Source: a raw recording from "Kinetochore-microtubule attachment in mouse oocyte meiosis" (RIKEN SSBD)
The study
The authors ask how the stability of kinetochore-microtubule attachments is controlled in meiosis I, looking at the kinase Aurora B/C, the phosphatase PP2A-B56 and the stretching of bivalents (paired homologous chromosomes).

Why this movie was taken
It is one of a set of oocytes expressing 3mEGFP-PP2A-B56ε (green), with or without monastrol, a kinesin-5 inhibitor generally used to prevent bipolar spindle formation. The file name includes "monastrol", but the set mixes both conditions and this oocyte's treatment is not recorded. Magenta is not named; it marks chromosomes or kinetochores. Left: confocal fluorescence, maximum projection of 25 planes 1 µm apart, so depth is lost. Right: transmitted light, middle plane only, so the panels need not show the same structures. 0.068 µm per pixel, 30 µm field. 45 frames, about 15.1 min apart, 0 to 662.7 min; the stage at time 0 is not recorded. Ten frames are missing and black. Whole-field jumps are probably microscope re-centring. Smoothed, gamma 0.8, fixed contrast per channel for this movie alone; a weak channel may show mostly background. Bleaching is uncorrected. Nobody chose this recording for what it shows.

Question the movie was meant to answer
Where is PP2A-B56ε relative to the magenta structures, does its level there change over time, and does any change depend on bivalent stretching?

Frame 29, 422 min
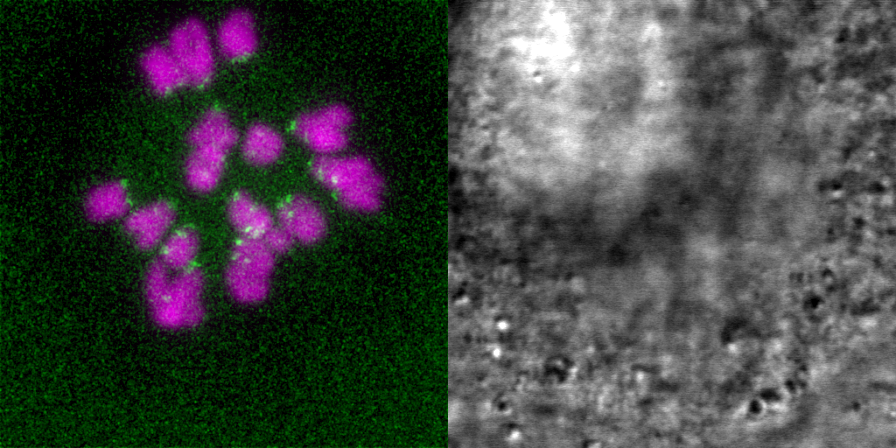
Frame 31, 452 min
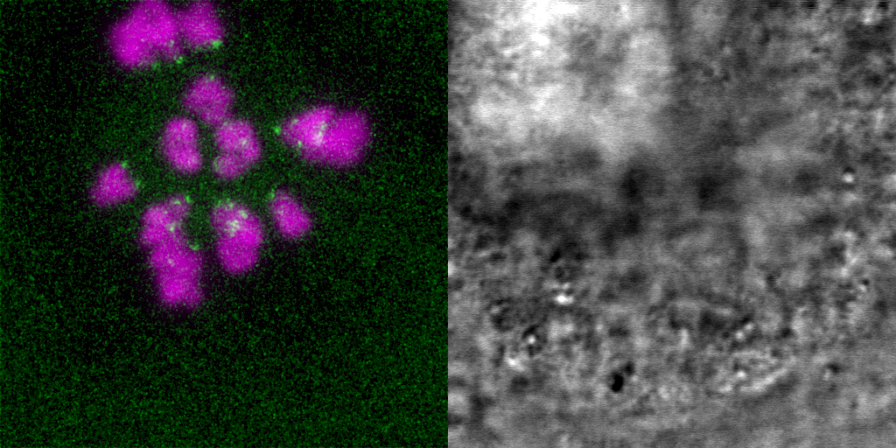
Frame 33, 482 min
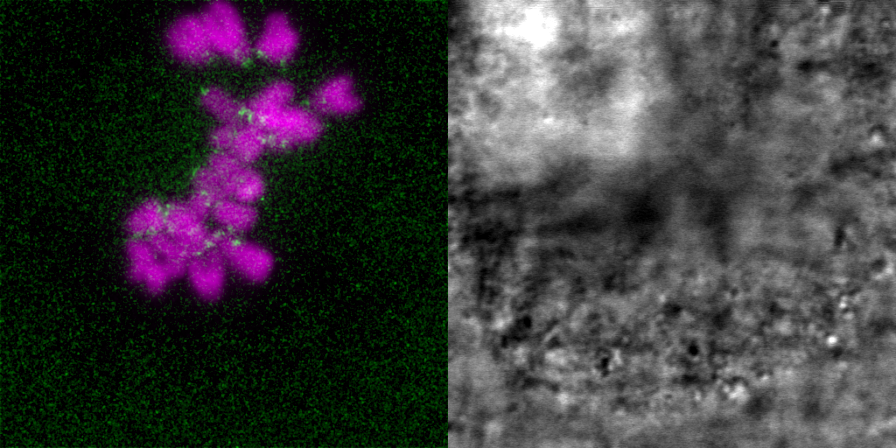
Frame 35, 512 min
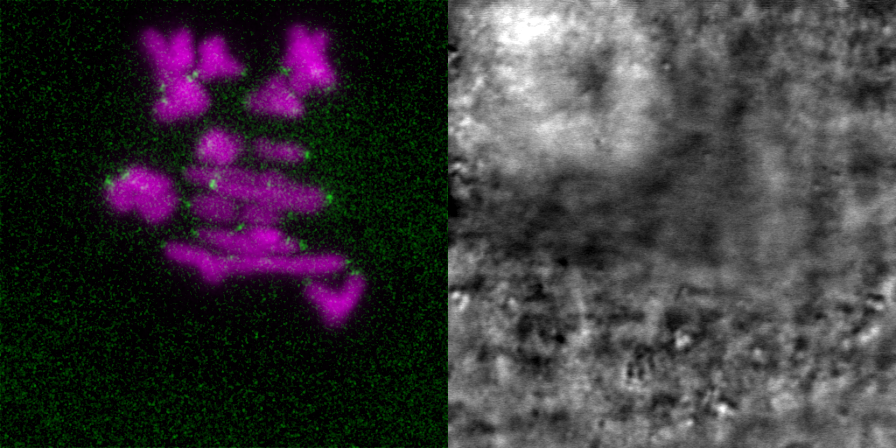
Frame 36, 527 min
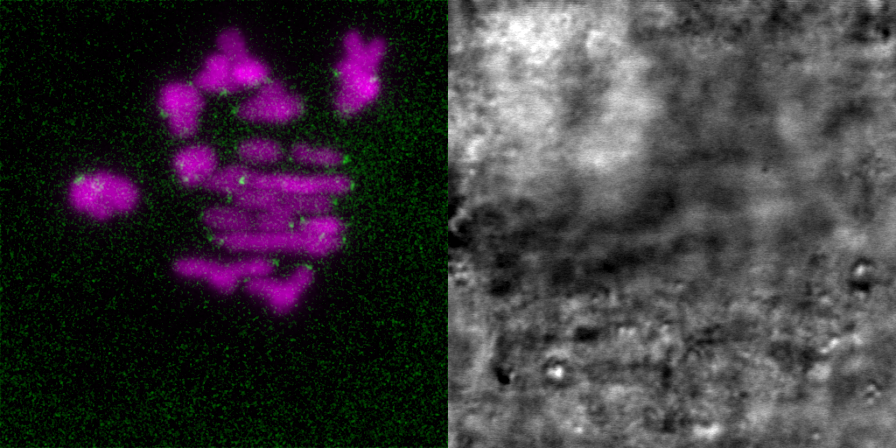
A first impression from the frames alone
Late, rapid change from a ring with inward-facing foci to a parallel stack of stretched bivalents. Seen: for about four hours after nuclear breakdown the bivalents surround a common centre with foci facing inward. They collapse into a crooked band at 482 min and are a stack of parallel rods by 512 min. Inference: a monopolar or ball-shaped spindle may have become bipolar within about an hour, as a partially inhibited kinesin-5 could allow. An already bipolar spindle turning from end-on to side-on view predicts much the same projection. If it is true bipolarisation, one oocyte would supply its own before/after comparison for PP2A-B56ε and stretch.

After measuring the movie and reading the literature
Chromosome ring becomes a spindle-like stack, somewhat late
In this egg cell the paired chromosomes sat around a common centre for about four hours and then lay stretched in parallel within about half an hour, which looks like the normal switch to a two-ended spindle and also happens in two of the three companion movies.

What decides the cause could not be tested: there are no depth stacks, no labelled microtubules or poles, and no treatment record. What can be tested is whether the rearrangement is there, and whether it is unusual.

It is there. After the nuclear envelope breaks down (196-211 min), the bivalents surround a common centre for nearly four hours with PP2A-B56ε foci on their inner faces. At 482 min they form a narrow crooked band, still globular; by 512 min many are parallel rods. Edge alignment rises from at most 0.10 to 0.18, then 0.33, and the inward offset of the foci drops from 0.6-1.6 µm to around zero. The along/across ratio rises from at most 1.18 to 1.46-1.96, although median length hardly changes. Landmarks in transmitted light barely move. Several outer bivalents do not take part.

Projection could account for part of this. The set narrows in one direction only, as tilt would do, and overlap can lengthen rods. Against tilt alone, the set is already narrow at 482 min without showing rods, and bivalents are thicker before than after. The focus offset is less decisive: at 482 min it overlaps that of L8 at a stage I read as near end-on. I infer real stretching on a newly bipolar spindle, perhaps with some tilt.

It is not unusual. Two of three companion oocytes make the same change from an inward-facing ring, at 4.3-4.8 h (L8) and 3.5-4.0 h (L6) after breakdown, against 5.0-5.5 h here. The third, L18, keeps a monopolar-looking rosette: none of 27 usable frames after breakdown reaches the 0.20 alignment level, though it touches 0.19, and its foci still face inward 8.9 h after breakdown. That it was drug-blocked is my inference. Published controls become stably bipolar 3.4 ± 1.3 h after breakdown (PMC7253481), so this oocyte is about 1-1.6 SD late. A partial kinesin-5 block is not needed but is not excluded: KIF11-reduced oocytes also leave outer bivalents unstretched, as some are here.

As a before/after comparison for PP2A-B56ε the movie is poor: focus amplitude declines smoothly with general green fading and shows no step at stretching.

The source paper could not be opened; its abstract treats stretching as a normal stage. This is one slow example of a known process, in one oocyte of unknown treatment.

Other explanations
1. Already stretched plate turning from end-on to side-on, as the sole cause (about 12%). The depth test cannot be run.
For: spread narrows in one direction only in frames 29-33, so tilt may well contribute. The frame 33 focus offset (0.59 ± 0.26) overlaps L8 frames 17-20 (0.28-0.63), which I read as a near end-on stage of early stretching; no companion gives a certain end-on view of a fully stretched plate.
Against: at frame 33 the set is already narrow yet bivalents are globular (ratio 1.15), with rods only afterwards. Offsets in frames 16-32 (0.81-1.62) exceed that L8 range. Bivalents are wider before than after.

2. Partial monastrol inhibition, then escape (about 14%).
For: the file name, the delay, and stretched inner with unstretched outer bivalents, which resembles KIF11-reduced oocytes (PMC12457643).
Against: 2 of 3 companions make the same change; the timing is near the published control range. Not excluded.

3. Damage or overexpression in an unhealthy oocyte (about 5%).
For: strong green fading and a disrupted last frame.
Against: does not predict an ordered array.

4. Display, drift or splice artefact (about 1%). Against; the change is in shape and spans many frames.

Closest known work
- Nearest: PMC7253481 (opened). Same: mouse oocytes slowly convert an apolar or multipolar microtubule mass into a stable bipolar spindle 3.4 ± 1.3 h after NEBD; monastrol is described as blocking bipolarisation. Differs: microtubules labelled, not PP2A-B56ε.
- PMC12457643 (opened). Same: a spherical spindle elongates and stretches bivalents; reduced KIF11 leaves outer bivalents unstretched. Differs: gene dosage, 3D inter-kinetochore distances.
- PMC12214816 (opened). Same: delayed bipolarisation in mouse oocytes. Differs: MPS1 inhibition.
- PMC7363986 (opened). Same: stretching ends about 4 h after breakdown, cited from Yoshida 2015. Differs: vitrified oocytes.
Left as new: nothing established; only one slow example.

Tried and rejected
- Whole-frame spread and object counts: ring and stack overlap on them.
- Oriented-opening lengths returned no output; replaced by run lengths.
- Watershed bivalent widths: no discrimination, because bivalents merge.
- Focus offset with a noise-based threshold: it fell to about 0.1 µm in late L18 while detections doubled. Repeated with the brightest 24 foci, it stays at 0.90-1.12 µm in frames 37-44, so the fall was a detection artefact.
- A coherence cut of 0.13 with L18 measured only from frame 26: wrong once all frames were run, since L18 reaches 0.19. Replaced by 0.20 and the timings recalculated.
- Main-movie focus offsets after about frame 40 are not used: they scatter from -0.51 to +0.77 µm, and noise detections outnumber real ones.
- Individual stretch and paired-focus distance in depth cannot be measured from projections.

